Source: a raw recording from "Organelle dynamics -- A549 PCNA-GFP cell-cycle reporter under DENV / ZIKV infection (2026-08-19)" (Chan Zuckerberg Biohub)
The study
A549 human lung adenocarcinoma cells, endogenously tagged with PCNA-GFP, were left uninfected (well B2) or infected with dengue (B3) or Zika virus (B4) at MOI 5, and imaged live in 3D on the mantis correlative label-free and light-sheet microscope. There are 25 fields per condition, and each condition is a single well; fields of one well can overlap.

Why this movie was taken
It is one of many recordings in a collection pairing a cell-cycle reporter with label-free imaging during infection; nobody chose it for what it shows. This field is from the dengue well. Left: PCNA-GFP (white), a reporter of DNA replication foci in S phase. Right: label-free phase of the same field, one plane. 67 frames, 30 min apart, 5 to 38 h after infection; 0.227 µm per pixel. Virus was added before filming. No channel reports which cells are infected. Fluorescence is a projection that may not span the full cell depth, shown with gamma 0.55 and fixed contrast; the brightest parts can saturate. Bleaching, drift and focus are uncorrected.

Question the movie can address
How do PCNA-GFP signal and pattern, cell division, and cell shape and number behave over time in a dengue-exposed culture, compared with the uninfected and Zika wells?

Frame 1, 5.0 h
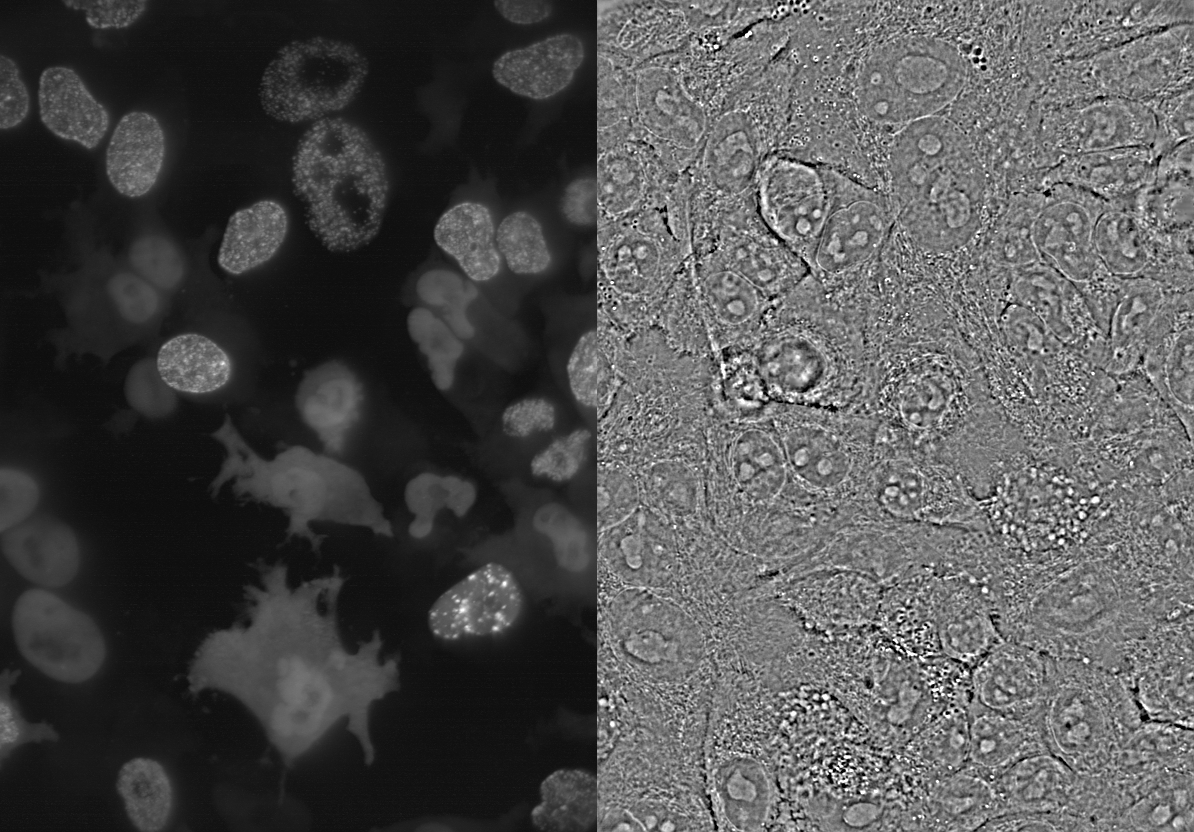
These A549 lung epithelial cells form a crowded, nearly continuous sheet whose cell cycle is reported by PCNA, the sliding clamp that rings DNA and tethers polymerases during replication. Free PCNA looks smooth in G1 and G2 nuclei; in S phase it gathers into foci, typically fine and numerous early, then fewer and larger as late-replicating heterochromatin is copied. Dengue, an RNA virus, replicates on ER membranes in the cytoplasm, so the experiment asks whether exposure indirectly alters replication, division or survival.

At 5 h the culture is unsynchronised and actively replicating. Many nuclei carry fine PCNA speckles, one has large bright foci typical of late S, and several are smooth, consistent with G1 or G2. Two unusually large nuclei, probably polyploid, are speckled except over their nucleoli, which phase shows clearly. I see no definite mitosis.

Some spread cells with spiky edges hold much PCNA in the cytoplasm yet retain a visible nucleus, which argues against mitotic release; a non-cycling or stressed state is possible. Other nuclei are lobed, and some cells are packed with vesicles or droplets. So early after exposure, these features may be pre-existing heterogeneity, and no signal identifies infected cells.

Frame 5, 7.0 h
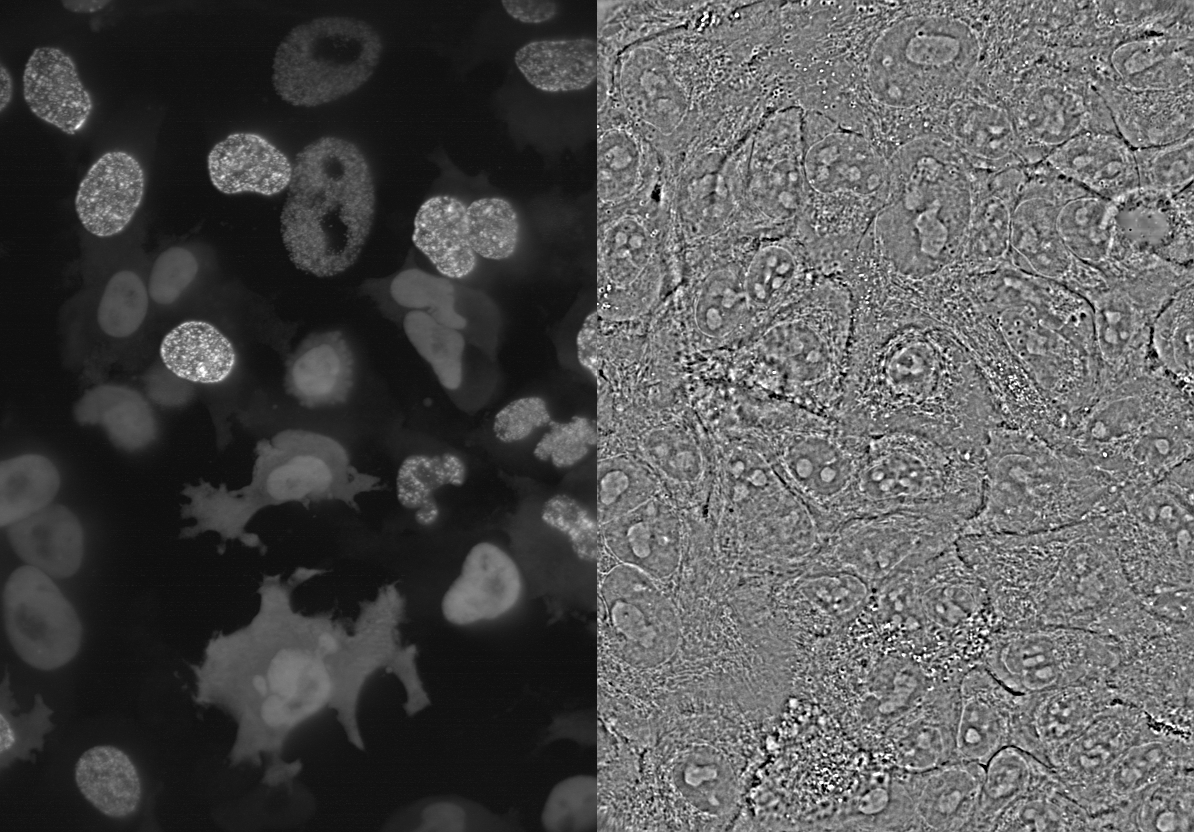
The cell cycle keeps moving in both directions across S phase in this exposed culture. The nucleus with large late-S foci loses them within one 30-min step, by 5.5 h, and stays smooth and bright: it has finished replication, PCNA is released from DNA, and the cell is now in G2. A strongly lobed nucleus does the reverse, gaining faint foci at 6.0 h that strengthen to 7.0 h, so it was in G1 and is firing origins despite its shape. A second irregular nucleus nearby also becomes speckled.

Ongoing S-phase nuclei brighten, probably as PCNA accumulates. The two giant nuclei instead fade toward finer, weaker speckling; slowing replication or a focus change could explain this. The spread, cytoplasm-rich cell repeatedly remodels its protrusions, so it is alive and motile.

Many nuclei visible in phase show little or no PCNA-GFP, so the reporter samples only part of the sheet. These cells cycle too: one rounds up at 6.0 h around what looks like condensed chromosomes, has flattened by 6.5 h, and two nuclei lie there by 7.0 h, probably a division. A blurred rounded body beside the paired S-phase nuclei at 7.0 h cannot be classed. Nothing here indicates a dengue-specific effect.

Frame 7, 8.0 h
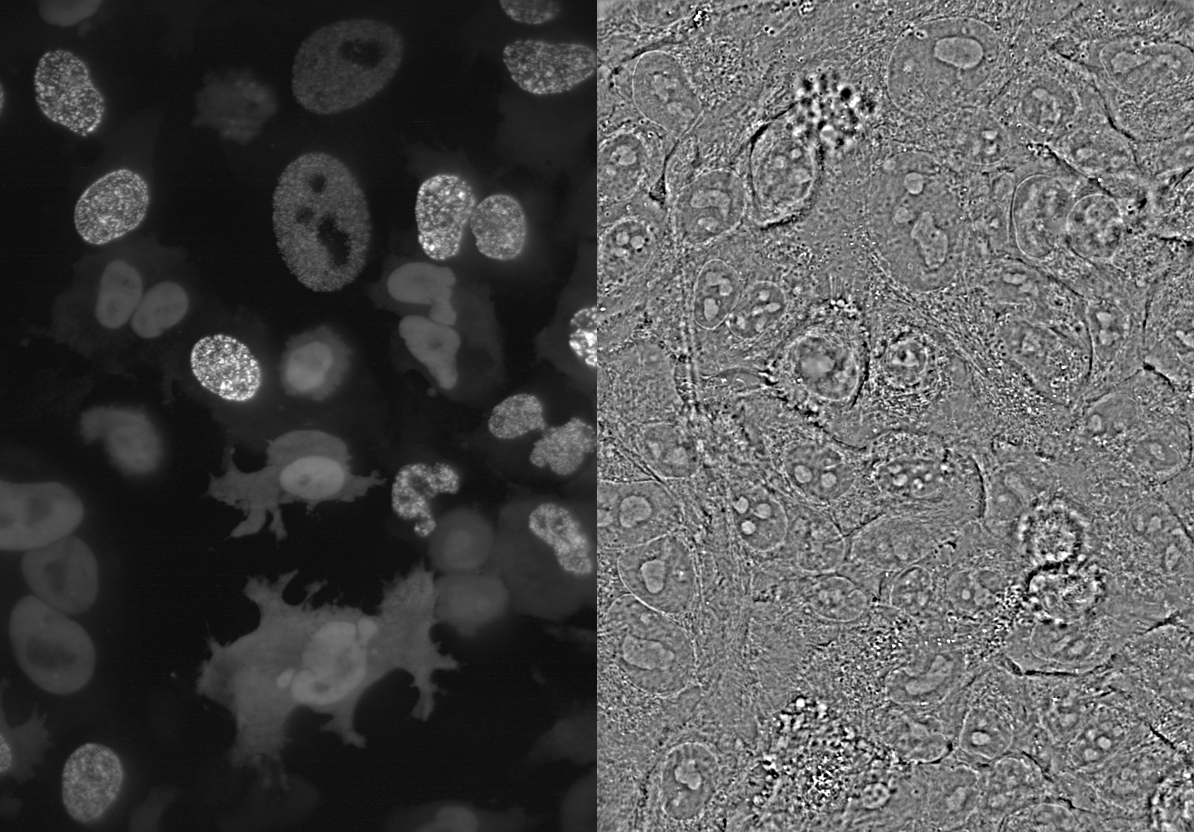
Division and death now occur side by side in this sheet. The bright, smooth G2 nucleus, probably the one that finished replicating by 5.5 h, enters mitosis: by 7.5 h the cell is a sphere with PCNA spread throughout it, because the nuclear envelope has broken down. By 8.0 h there are two rounded daughters, so this cell goes from intact nucleus to separation within an hour.

The speckled S-phase cell beside a giant nucleus instead collapses. Between 7.0 and 7.5 h its replication foci vanish and its PCNA shrinks into a small, smooth body while phase shows clustered blebs; by 8.0 h only a dim, ragged remnant is left. This looks like apoptosis, and replication stress or infection are possible causes, but one death cannot distinguish them from background loss.

Elsewhere, a bright S-phase nucleus gains fewer, coarser foci, consistent with progress toward later S, while its cell contracts around it. The giant nuclei remain weakly speckled.

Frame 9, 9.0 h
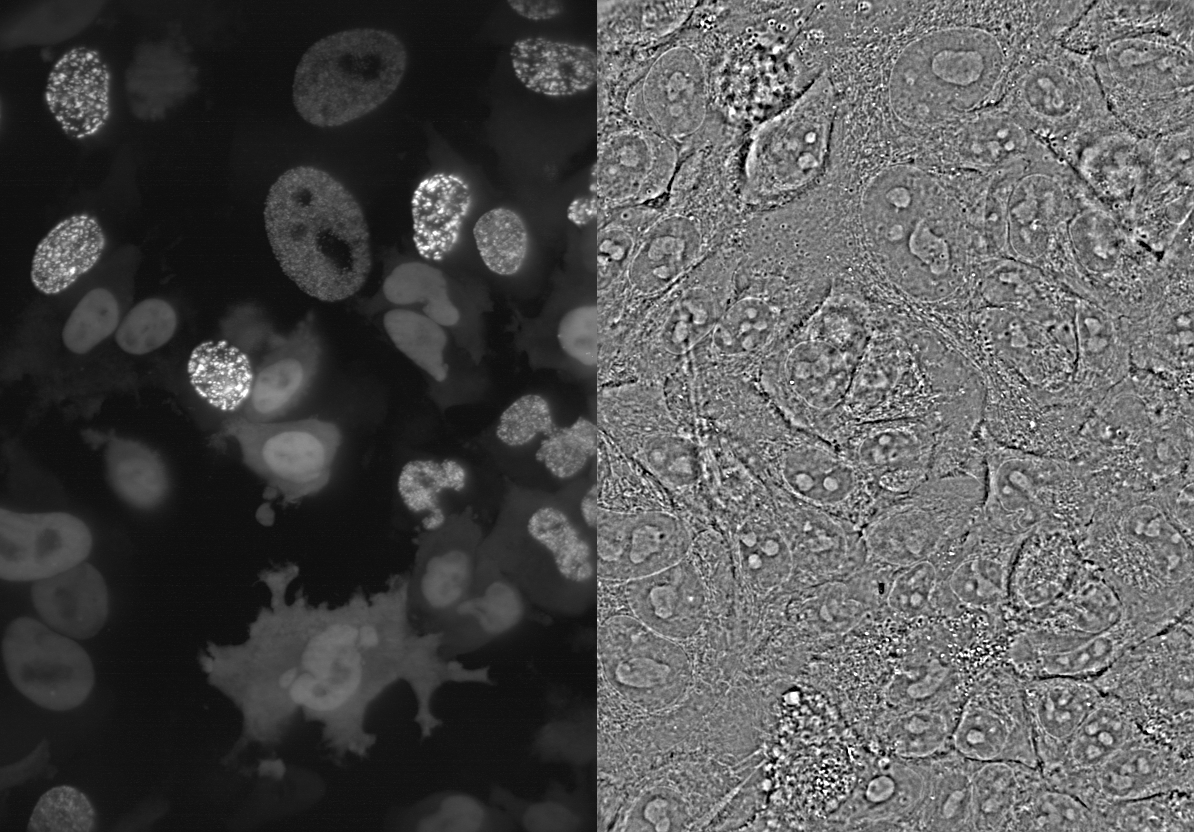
The new daughters are leaving mitosis while several neighbours advance through S phase. At 8.0 h the pair was round with PCNA spread throughout; by 9.0 h both have flattened and show distinct, smooth nuclei brighter than their cytoplasm. Their nuclear envelopes have therefore re-formed and PCNA is being re-imported, as expected for early G1. One daughter nucleus is strongly curved, as some can be just after division.

In at least three S-phase nuclei the foci become brighter and fewer against darker nucleoplasm, probably as replication moves into later-replicating chromatin. A nucleus at the field's edge loses its large foci by 8.5 h and becomes smooth, consistent with S-phase completion and entry into G2. The giant nuclei stay finely speckled.

The rounded, cytoplasm-rich cell beside the brightest S-phase nucleus respreads with one nucleus, so its rounding was not division. A spiky neighbour retracts, leaving small PCNA-containing fragments. The apoptotic-looking remnant persists, dim and blebbed. Most cells thus still cycle, with no recognisable dengue effect.

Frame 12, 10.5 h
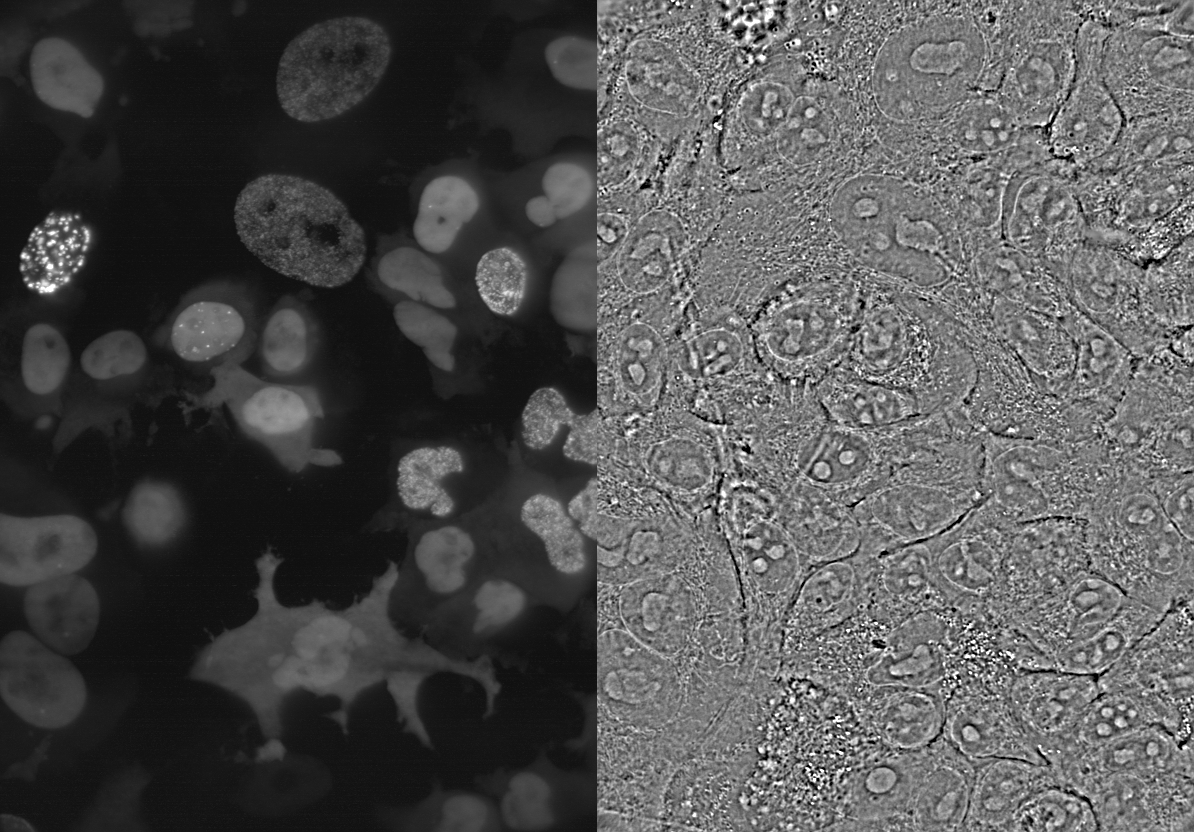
A cohort of cells completes genome replication, and each hands its PCNA from DNA back to the nucleoplasm. At least four nuclei with coarse late-S foci become nearly smooth but stay bright, so the clamp is probably unloaded rather than destroyed, and the cells are now probably in G2. The nucleus beside the giant one goes from many foci to a few dots in 30 min, and the dots then fade by 10.5 h. These are probably the last replicating regions or clamps not yet unloaded.

The brightest cell gathers its foci into large clumps by 10.0 h, then keeps only scattered dots. Its compact nucleus enlarges as the cell relaxes, so that contraction led to neither division nor death.

Another nucleus reaches the sparse, large-focus stage, while lobed and giant nuclei remain finely speckled, probably replicating more slowly or from a later start. The daughters stay smooth, as in G1, and the curved nucleus straightens. At the field's edge, where a nucleus finished S phase at about 8.5 h, PCNA fills a rounded body without a nuclear outline at 10.5 h, probably mitotic entry, although the cell is cut off. Thus S phase can be completed in this exposed culture, though these cells' infection status is unknown.

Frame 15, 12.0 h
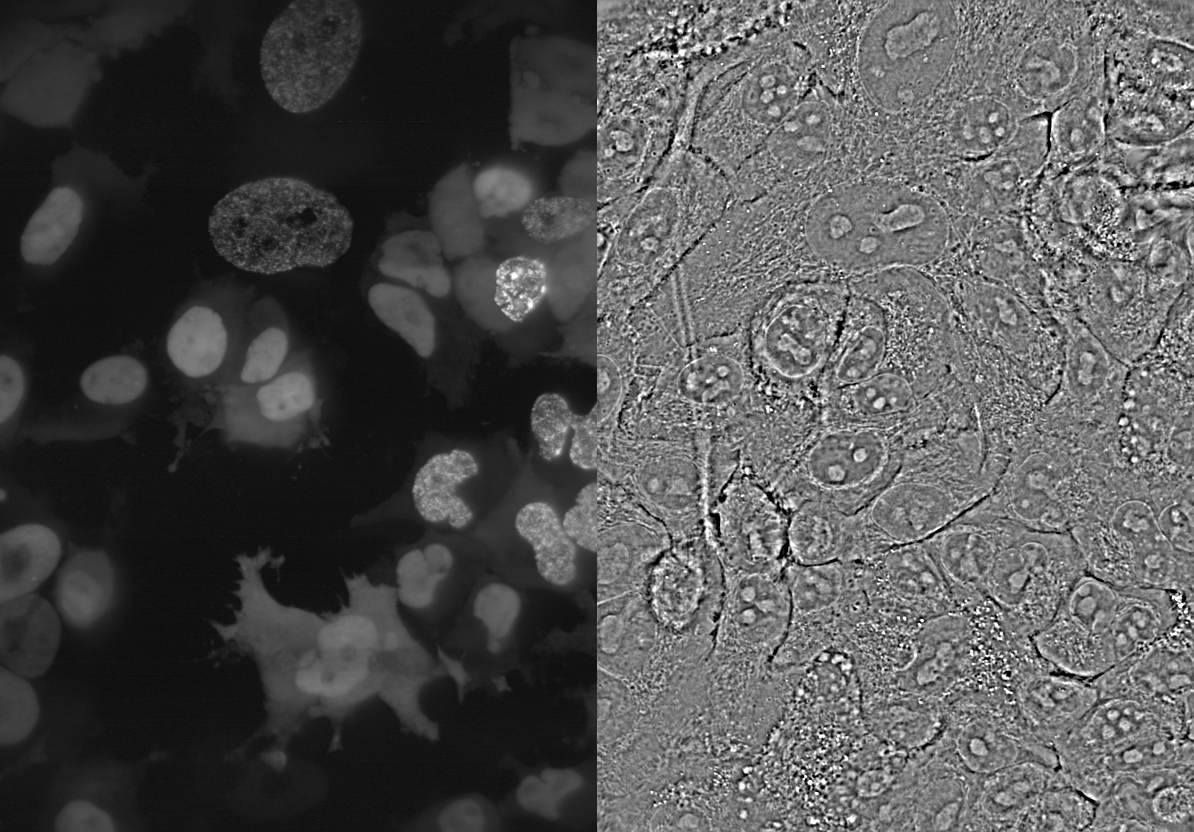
The sheet moves through both exits of the replicative cycle: S phase ends in some cells, and others divide. The nucleus with the brightest late-S foci drops nearly all of them by 11.0 h and its last dots by 12.0 h. The nearby nucleus that had only scattered dots is smooth by 11.5 h. That supports reading those dots as the tail of replication rather than persistent damage.

Between 11.0 and 11.5 h, three nuclei that had finished replication by about 10.0 h, two along the upper margin and one beside the giant nuclei, lose their outlines and their PCNA spreads dimly through rounded cells. A dark bar crosses the one beside the giant nuclei, most likely a metaphase plate that excludes unbound clamp. By 12.0 h paired bodies have replaced the rounded cells, so G2 and mitosis were each completed quickly. A PCNA-poor cell also divides lower in the sheet, with two parallel chromosome-like bars at 12.0 h.

One small S-phase nucleus gathers brighter, coarser foci, approaching late S. The lower giant nucleus shows clearer speckles, which weakens the idea that its replication was stopping; its S phase has lasted at least 7 h. None of this requires a viral effect.

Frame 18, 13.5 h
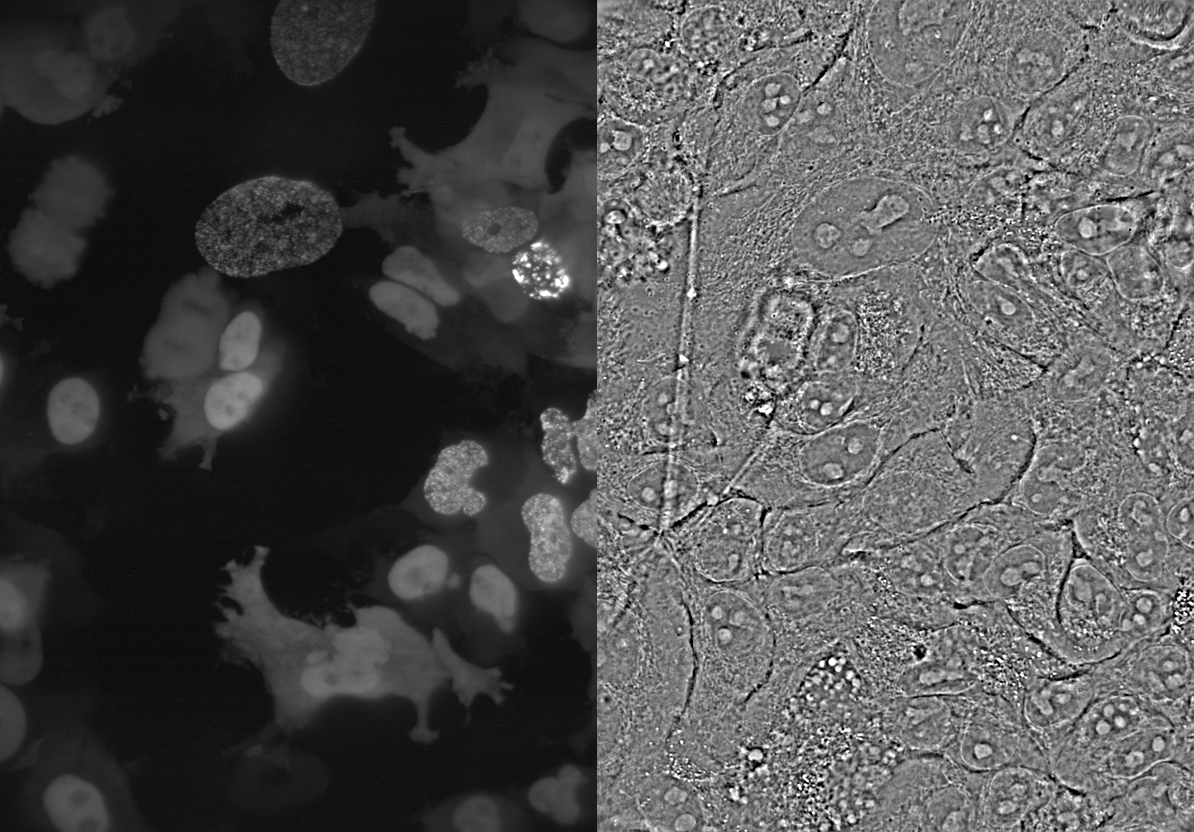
Two G2 cells enter and pass through mitosis, so the sheet still converts finished S phases into divisions. The smooth nucleus near the upper left margin is intact at 12.5 h. By 13.0 h its cell is a sphere with PCNA throughout and a faint dark band, perhaps the metaphase plate, and by 13.5 h it is two ruffled lobes, probably in cytokinesis. Its blebs could suggest death, but the symmetry favours division.

Below the giant nucleus, the large smooth nucleus becomes less sharply bounded at 13.0 h. By 13.5 h its PCNA fills an elongated cell crossed by two parallel dark bars, most likely separating chromosome sets that exclude the unbound clamp. Envelope breakdown to anaphase thus takes about 30 min, giving no hint of a mitotic delay.

The small late-S nucleus concentrates PCNA into fewer, larger foci against darker nucleoplasm, while the lower giant nucleus stays finely speckled after at least 8.5 h. The divisions begun along the upper margin at 11.5 h have succeeded: by 13.0 to 13.5 h their daughters lie flat with nuclei that phase outlines and that are again richer in PCNA than the cytoplasm.

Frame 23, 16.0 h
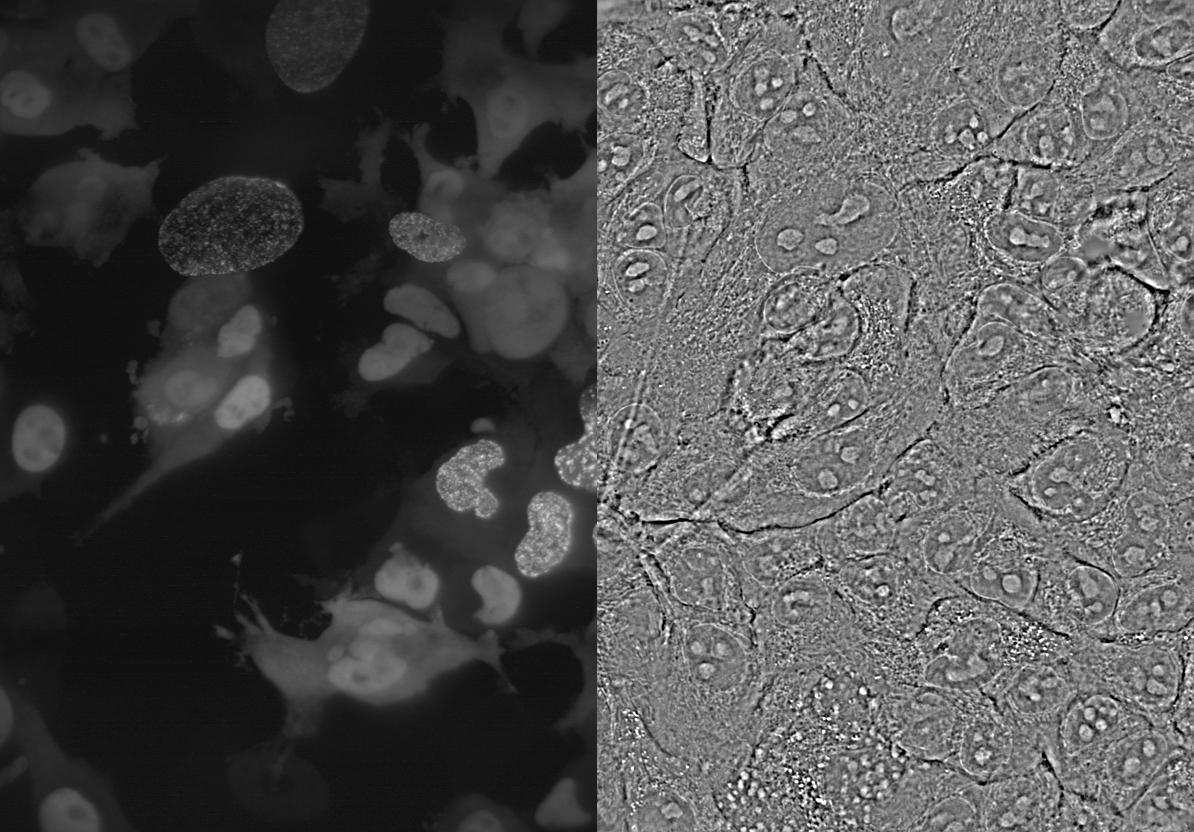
The system runs one cell through the last leg of its cycle: the small late-S nucleus unloads PCNA between 13.5 and 14.0 h, going from large, bright foci to a few faint dots. It then enlarges and stays smooth through 15.5 h. By 16.0 h its nuclear outline is gone and PCNA fills a big sphere, which phase shows as a rounded cell, so its envelope has probably broken down. This short G2, about 2 h, resembles that of the first cell seen dividing and gives no sign of a G2 delay.

The two earlier mitoses also resolve. The ruffled upper-left pair rounds, then respreads, with separate nuclei visible in phase, supporting division rather than death. Below the giant nucleus, phase shows two daughters, and the lower one has a PCNA-enriched nucleus by 15.0 h, as import resumes.

Both lobed nuclei remain speckled. The lower giant nucleus dims but keeps its foci after 11 h, probably reflecting slow replication of a larger genome, though bleaching may contribute to the dimming.

